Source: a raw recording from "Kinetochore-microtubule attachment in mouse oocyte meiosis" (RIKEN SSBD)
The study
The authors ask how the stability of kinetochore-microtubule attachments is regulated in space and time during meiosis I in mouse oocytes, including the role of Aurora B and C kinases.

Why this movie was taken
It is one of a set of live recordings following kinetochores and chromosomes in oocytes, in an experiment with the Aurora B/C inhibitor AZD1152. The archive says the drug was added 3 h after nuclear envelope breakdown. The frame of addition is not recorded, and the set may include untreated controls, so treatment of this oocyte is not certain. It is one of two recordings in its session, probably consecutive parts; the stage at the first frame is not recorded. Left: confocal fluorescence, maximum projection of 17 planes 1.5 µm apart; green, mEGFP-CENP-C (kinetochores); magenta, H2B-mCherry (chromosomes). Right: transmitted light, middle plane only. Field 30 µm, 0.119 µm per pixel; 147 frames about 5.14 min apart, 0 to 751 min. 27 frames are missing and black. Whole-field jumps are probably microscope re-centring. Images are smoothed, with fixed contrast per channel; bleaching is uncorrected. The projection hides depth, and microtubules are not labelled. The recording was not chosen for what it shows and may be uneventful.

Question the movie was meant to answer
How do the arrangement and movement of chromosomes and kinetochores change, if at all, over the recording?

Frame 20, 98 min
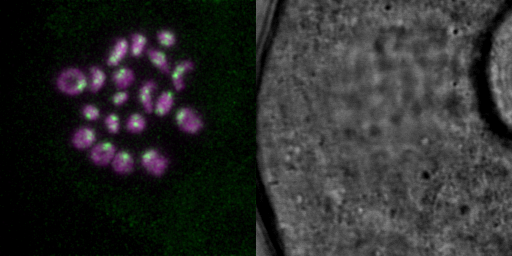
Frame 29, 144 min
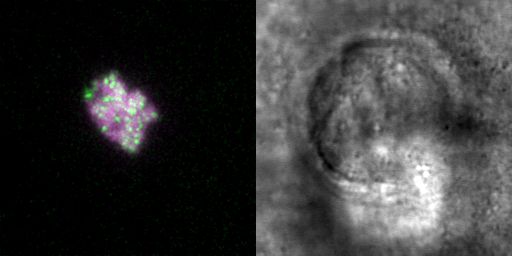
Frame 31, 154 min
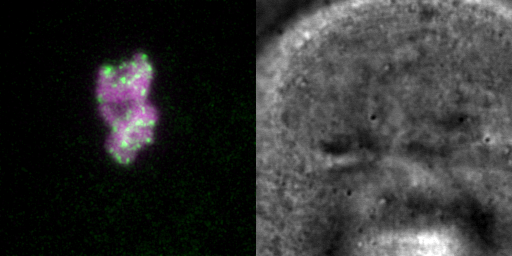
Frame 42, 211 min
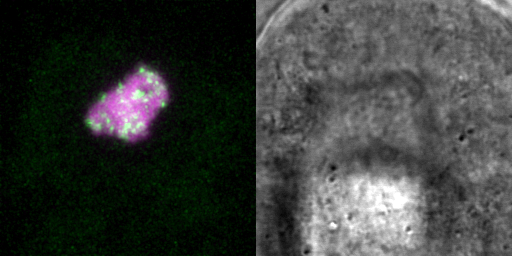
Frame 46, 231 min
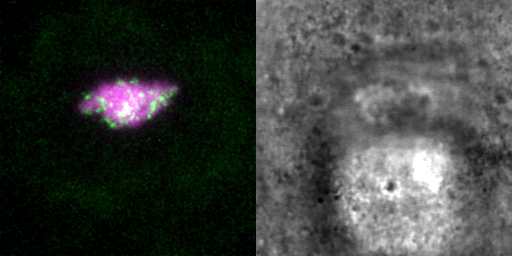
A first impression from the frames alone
An oversized polar-body-like protrusion forms around the whole chromosome mass, is pinched at its base, then loses its border. Seen: by 139-144 min all visible H2B lies as one mass inside a curved outline. Creases flank the base at 154 min, a nearly closed outline about 28 µm wide shows at 190 min, and its lower border is gone by 211 min. H2B does not fall by half. Inference: the cell starts cytokinesis around unsegregated chromosomes, then the furrow regresses and returns nearly all of them to one cytoplasm. Polar-body retraction is known when Aurora B/C is inhibited (PMC3937256). Enclosing the whole set first is the less usual part. Treatment of this oocyte is unrecorded.

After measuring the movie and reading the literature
Oocyte starts a polar body, then undoes it
In one mouse egg cell, a bulge around the chromosomes began to pinch off and then lost its border, and the cell apparently kept all its chromosomes, an outcome already known when Aurora B and C kinases are blocked.

What could not be tested comes first. There is no membrane label, microtubule label or z-stack, and treatment is unrecorded. All that follows concerns one oocyte and one event.

During the first meiotic division a mouse oocyte normally separates homologous chromosomes and buds one set into a small polar body. Here that division appears to start and to be undone. Until 123 min, 35-41 kinetochore spots (middle threshold) fit 20 bivalents with unresolved sister kinetochores. At 139-149 min, after missing frames, a compact chromatin mass sits within a curved outline. At 154-164 min a dome with a basal cleft is seen from the side; by 180-190 min a nearly closed border surrounds all visible chromatin; by 206-211 min its lower part is gone.

The first report needs two changes. At 154-164 min the inner end of the chromatin reaches the creases, so the mass lies partly in the neck. And it is briefly two-lobed: 12-13 µm long, with H2B at the waist 0.61-0.72 of the flanks, against 0.84-0.96 just before. Kinetochores divide 19/20 and 18/20, but a two-group fit is weak, metaphase in L4 also has a kinetochore-poor centre, and one L4 metaphase frame overlaps in summed H2B. I infer a stalled start of homologue separation, at about 65%. Re-merging is less sure, because tilt of the mass in the projection could also hide the waist.

Retention of the full complement rests mainly on 42-54 spots in nine of nine usable frames afterwards (seven of nine exceed 40 at a stricter threshold), whereas L4 drops to 21-35 once one set leaves. H2B does not halve, but its projected sum varies widely in this cell, so it adds little. Counts below 40 at some later, scattered or clipped frames count against the claim.

L4 divided and kept its polar body; L8 and L16 stop too early. So 1 of 2 oocytes followed to anaphase shows the event, and nothing can be said of its frequency.

Cause is untested. Aurora B/C inhibition is the likeliest: extrusion then retraction is published when both kinases are blocked, is likened there to AZD1152, and gives polyploid oocytes (PMC3937256; PMC4534787). Obstruction by the droplet remains possible, although L4 divided beside one. Protrusion during anaphase is normal (PMC6168559).

The projection could have produced the apparent merging and the overlap of chromatin with the neck. It could not readily produce the cleft or the changing border, which are in the single transmitted plane, although rotation of the cell may change that view. The accessible abstract does not mention the event. It belongs to a known phenotype; only the possible order of re-merging and border loss is left as new.

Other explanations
1. Bivalents never began to part, about 30%. For: lobes never separate; elongated objects with kinetochores at both ends persist later. Against: H2B waist and length at 31-33.
2. The waist disappears through tilt, not re-merging, about 35% for that step. For: the axis turns between frames 33 and 35, and a tilt of roughly 35 degrees would shorten 12.9 to 10.6 µm and fill the gap in projection. Against: the mass stays unlobed through frames 36-46 at several in-plane orientations. Not separable without z-stacks.
3. Outline is another plane of the cell body after rotation, no furrow, about 10-15%. For: abrupt view changes at 25-28 and 30-31, single plane. Against: curved cleft at 33 and border changes over 35-41.
4. A second set lies outside the field or depth, about 7%. For: 30 µm field, missing frames. Against: spot counts above 40 later.
5. Droplet obstruction or phototoxicity as the cause, about 20%. For: droplet at the base. Against: L4 has a similar droplet and divided; one cell each.
6. Splice or bleaching, under 3%: the droplet and chromatin persist across frames and H2B does not fade.

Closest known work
Nearest: PMC3937256 (opened). Mouse oocytes expressing dominant-negative AURKC, which blocks AURKB and AURKC, first extrude and then retract polar bodies (about 95% failure). The paper likens this to ZM447439 and AZD1152, and reports univalents and 100% polyploidy. Same: extrusion, retraction, complement retained. Differs: 20-min imaging; the passages read do not describe where chromatin lies relative to the furrow. Left as new: only that detail, in 1 cell.
PMC4534787 (opened), review: Aurora-C kinase-dead or high-dose ZM447439/AZD1152 cause meiosis I cytokinesis failure and polyploid oocytes. The original report was not read (tried id PMC2903666 was not in the collection).
PMC4542505 (opened), review: AURKC-DN oocytes retract polar bodies.
PMC8102010 (opened): some Aurka-KO oocytes with reversine retract the polar body; different perturbation, same outcome.
PMC6168559 (opened; abstract, introduction and methods passages only): the cortex protrudes while anaphase progresses, a normal reason for chromatin in a protrusion; nothing on retraction in those passages.
PMC5268449, PMC3878103 and PMC12017502 (opened): no matching retraction in the passages returned.

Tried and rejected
Kinetochore-poor centre as proof of anaphase: rejected, L4 metaphase has it. Two-group kinetochore fit: inconclusive and negative from frame 33. H2B sum as a conserved quantity: rejected, it ranges from about 1590 to 4400 in this cell; only the failure to halve is kept, as weak support. Low H2B at frames 28-30 as chromatin loss: rejected, it recovers at 31. Exact chromosome counts after the event: not used, thresholds and clipping change them. My first draft gave 49-56 spots at frames 51-60 and 35-40 during the event; a check gives 42-54 and 28-39, now corrected. Frequency: untestable with one relevant comparison oocyte.

